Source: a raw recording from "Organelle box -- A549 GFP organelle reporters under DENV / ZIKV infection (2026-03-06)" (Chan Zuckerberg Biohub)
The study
Live A549 human lung adenocarcinoma cells, each well carrying one GFP-tagged organelle marker, were imaged in 3D every 6 h on a spinning-disk confocal in two uninfected wells, one Dengue-infected and one Zika-infected. The collection allows comparison of organelle markers with and without infection.

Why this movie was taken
It is one uninfected control field (well A4) of the ATG101 set, which has 17 uninfected, 9 Dengue and 8 Zika fields. It was not chosen for what it shows and may be uneventful. Left panel: GFP-tagged ATG101, a marker for autophagosome formation sites, as a maximum projection that may not span the cells' whole depth; reduced in size, gamma 0.7, fixed contrast, brightest parts can saturate. Right panel: same field, label-free phase reconstructed from brightfield, one plane. No nuclear, membrane or infection channel is shown. Scale 0.353 µm per pixel. Only 4 frames, at 0, 6, 12 and 18 h after the first frame; cells can move, divide or detach unseen between frames. No bleaching, drift or focus correction was added. Fields of one well may overlap and are not independent replicates.

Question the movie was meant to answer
Without virus, how do the ATG101 signal's distribution and brightness, and the cells' number, shape and arrangement, compare across the 18 h?

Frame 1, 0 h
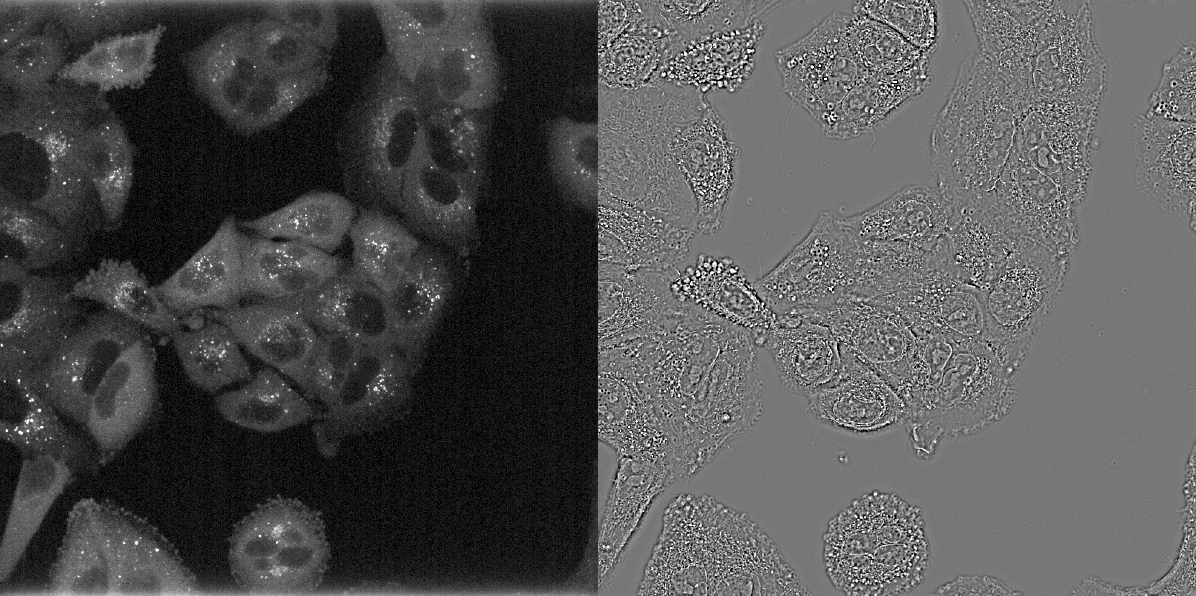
These A549 cells, a lung carcinoma line that grows as epithelial islands, carry GFP on ATG101, a small HORMA-domain protein. In other work, ATG101 pairs with ATG13, stabilises it and joins ULK1 and FIP200 in the complex that starts autophagy. Most of the complex is dispersed in the cytosol. When nutrients or growth signals fall, mTORC1 inhibition lifts and the complex gathers at ER-associated sites, recruits the lipid kinase VPS34 and leaves as the autophagosome matures. This uninfected field asks how that machinery and the cell layer behave over 18 h without virus.

At 0 h most ATG101 is in a diffuse cytosolic pool that largely spares the nuclei, and most cells also hold bright puncta, often clustered beside the nucleus. This fits basal autophagy initiation, but the spots could also include tagged-protein aggregates or autofluorescent lysosomes, and one time point cannot give flux. Cells already differ: the upper-island cells have a strong diffuse pool, and at lower left a bright, almost spot-free cell lies near dim cells with large puncta. Expression or cell thickness probably sets the cytosolic level.

The cells are subconfluent, covering roughly 60% of the field: a tightly joined central island borders open substrate, and flatter, larger cells lie around it. The knobbly-edged cell at the island's tip and the rounder isolated cell are probably less spread, whether from motility, recent division or stress.

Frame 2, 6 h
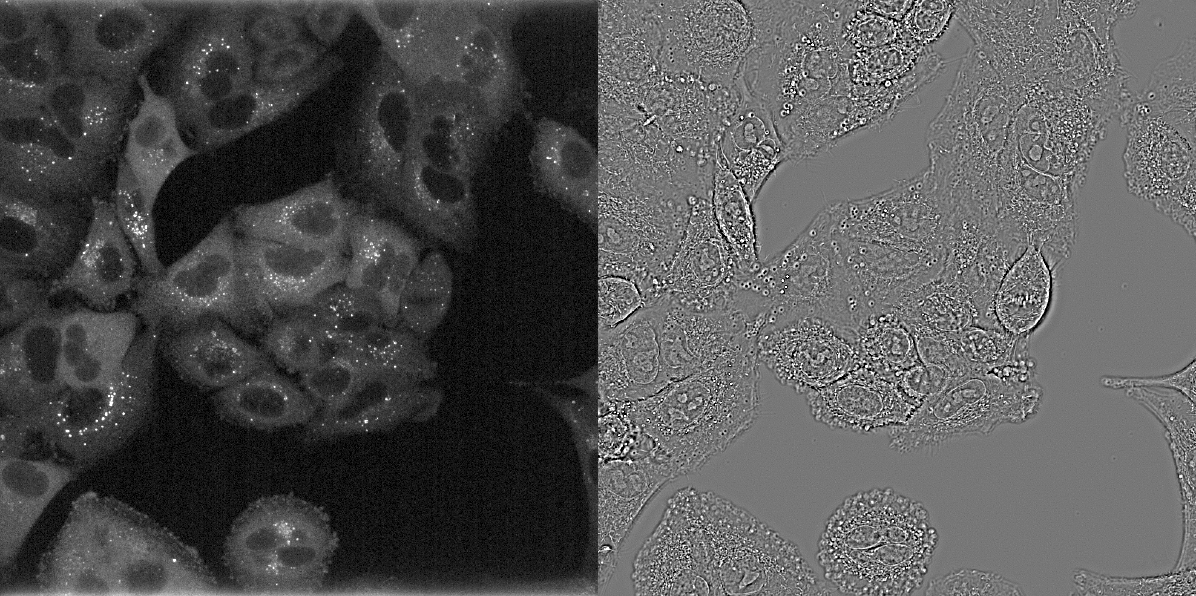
A cell at the island's outer edge is dividing: it has rounded up and its condensed chromosomes are lined up in a bar about 12 µm long across its short axis, a metaphase plate seen edge-on. ATG101 fills the rest of the cell, with no separate nuclear profile, and is partly excluded from the plate. Thin attachments still tie the cell to its neighbours and substrate. It lacks a perinuclear puncta cluster but keeps more than ten small, mostly faint, scattered spots. Other work disagrees on mitosis: ATG13 puncta, which last about 3 min, were reported to be repressed (PMC7138195), whereas CDK1 phosphorylation of ULK1 and ATG13 was reported to promote mitotic autophagy (PMC7282624). The remaining spots could be residual initiation, aggregates or lysosomes.

Elsewhere the cells have rearranged by spreading and crawling. Slender cells now bridge the gap between the left-hand cells and the island, their smooth concave free edge suggesting actomyosin tension between anchored ends. A better-spread polygonal cell sits where the knobbly one was, though a 6 h gap leaves its identity uncertain.

Puncta persist in most cells beside a diffuse pool, so nothing points to a field-wide rise in autophagy initiation. In the island's upper cells they now form crescents around the nuclei, probably because these cells have flattened. The isolated cell has stayed put, rounded and knobbly with several nuclear profiles, which makes recent division a weaker explanation and suggests a multinucleate or lobed-nucleus cell.

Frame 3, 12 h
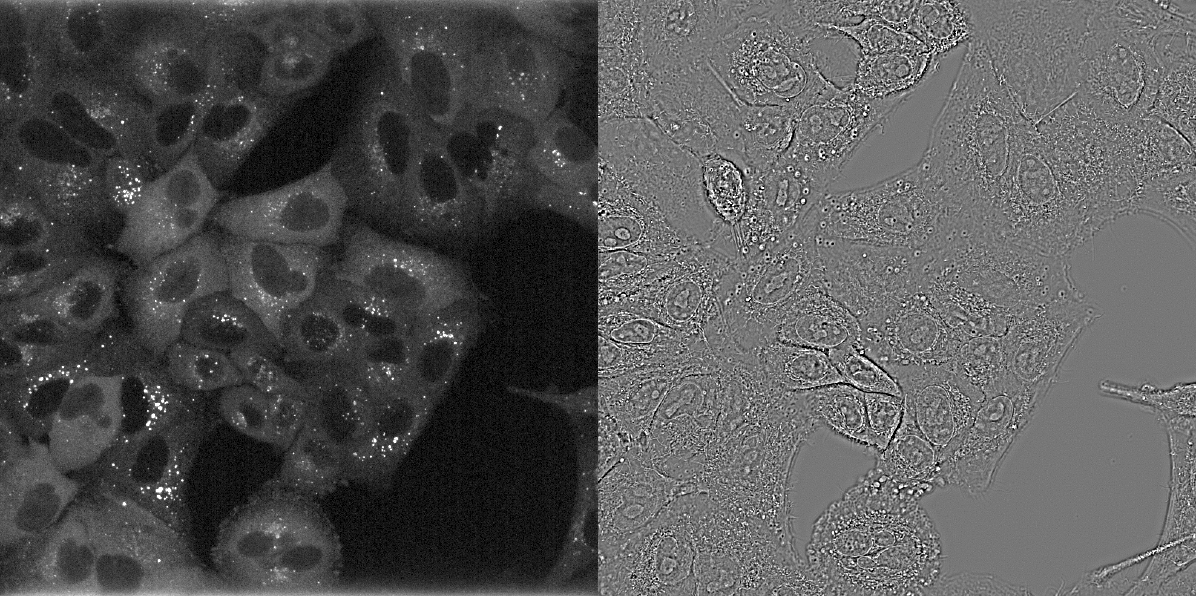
The layer is closing its gaps as neighbouring cells spread into open substrate and join, and cells now cover about 80% of the field. The left-hand sheet and island meet across most of their former boundary, leaving a small hole below and a wedge of open substrate above. The island has extended down to the knobbly cell, which has stayed in place and still shows two large nuclear profiles, supporting the multinucleate reading.

Division is probably adding cells too. The metaphase cell's rounded body is gone and spread interphase cells occupy the island's outer edge, as expected if it divided and its daughters flattened, though neither daughter can be identified. Deeper in the island, four small, sharply outlined cells sit in two pairs where two larger compact ones lay, as two unseen divisions would leave them; two other small cells already lay beside these at 6 h, so regrouping could look similar.

ATG101 still shows no field-wide shift, but puncta are less evenly shared between cells, while the spread of diffuse levels has not clearly grown. At lower left, dim cells carry large, bright puncta beside an almost spot-free cell with a strong diffuse pool, a contrast present since 0 h. Greater recruitment is possible, but initiation sites usually last minutes, so aggregates or lysosomal autofluorescence remain plausible. A compact upper-left cell is packed with puncta, so compactness alone does not hide or remove them.

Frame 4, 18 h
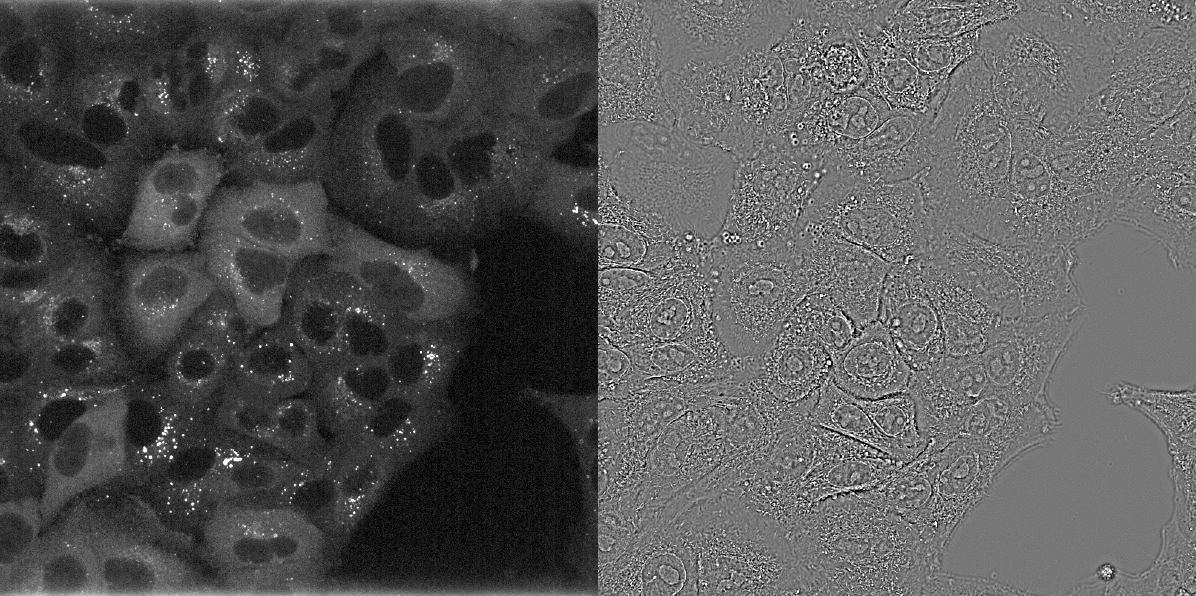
The cells have turned the patchy layer into a nearly continuous sheet on the left and centre, with about 85% of the field now covered. Neighbours have spread into the small hole and most of the remaining upper gap, and the lower island front has advanced, though open substrate remains to the right. A binucleate cell at the isolated cell's former place, probably the same one, has no knobbly margin and abuts new neighbours. If so, its edge was reversible and reflected poor spreading rather than death, although neighbours could also have overlapped its rim.

Some small cells in the island remain closely packed, including one adjoining pair, while others are broader; this fits post-division spreading, although no cell separation was caught.

ATG101 still shows no uniform shift. The upper-island cells keep the strong diffuse pool they have had since 0 h, with no clear rise, and still carry perinuclear puncta, though less punctate signal than at the start. Large puncta persist in the dim lower-left cells, favouring aggregates, lysosomal autofluorescence or repeated initiation over a single burst. The upper-left puncta-packed cell has left its place; a similar compact cell higher up may be the same one. Over 18 h, the layer reorganised far more than autophagy initiation visibly changed.

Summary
ATG101 helps stabilise the ULK1 autophagy-initiation complex, which in other work moves from cytosol to ER-associated sites when mTORC1 inhibition lifts. In these uninfected A549 cells, most ATG101 stayed in a diffuse cytosolic pool, with puncta in many cells, often beside the nucleus. This fits basal initiation, though puncta alone cannot show flux.

At 0 h the cells formed separate groups around a tight central island. By 6 h slender cells bridged the left-hand gap, and a cell at the island's edge was in metaphase, its chromosomes aligned and its ATG101 mostly diffuse with small scattered spots. By 12 h that rounded cell was gone, the left-hand cells and island had largely joined, and paired small cells suggested further, unseen divisions. By 18 h spreading had made the left and centre nearly continuous, leaving open substrate to the right. Meanwhile ATG101 puncta became less evenly shared between cells: dim lower-left cells kept large puncta, while upper-island cells kept the strong diffuse pool they began with.

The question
The movie answers partly. Across all four frames ATG101 remains diffuse plus punctate, without a field-wide switch. Its typical level per covered area falls by about a sixth, as flattening, a changing mix of cells or bleaching could produce, and spots per covered area do not rise. Puncta differ more between cells at 12 and 18 h, but the spread of diffuse levels does not clearly grow. Brightness comparisons are only qualitative: cells flatten, exchange places and may saturate, and bleaching is uncorrected. Cell occupancy rises from roughly 60% to 85%, and more nuclei are visible, probably through division plus movement into the field; one metaphase shows that cells were cycling. Cells broaden, knobbly margins smooth out, and gaps close, best seen by comparing 0, 12 and 18 h. Division rate, cell identity and autophagic flux remain unresolved. One control field cannot define the normal range.

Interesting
1. The metaphase cell at 6 h has no perinuclear puncta cluster, yet keeps more than ten small spots. Reports conflict on whether mitosis represses autophagy initiation (PMC7138195) or promotes autophagy (PMC7282624). The spots could be residual initiation or longer-lived aggregates or lysosomes. Confidence is high for metaphase, low for spot identity. Image ATG101 with FIP200 and a DNA dye every 30 s through mitosis, with a VPS34 inhibitor.

2. Large puncta recur in the lower-left cells in every frame, beside a bright, almost spot-free cell. Stalled initiation sites, aggregates or autofluorescent lysosomes could explain them. Confidence is high for recurrence, low for identity. Test untagged cells, photobleaching recovery, and LC3 and LAMP1 labels with bafilomycin.

3. The isolated cell with several nuclear profiles probably loses its knobbly margin and joins the sheet, so multinucleation, perhaps from failed cytokinesis, need not prevent spreading. Confidence is moderate for the shape change and multinucleation, because its nuclei are rearranged at 18 h. Image DNA and membrane in 3D every few minutes.

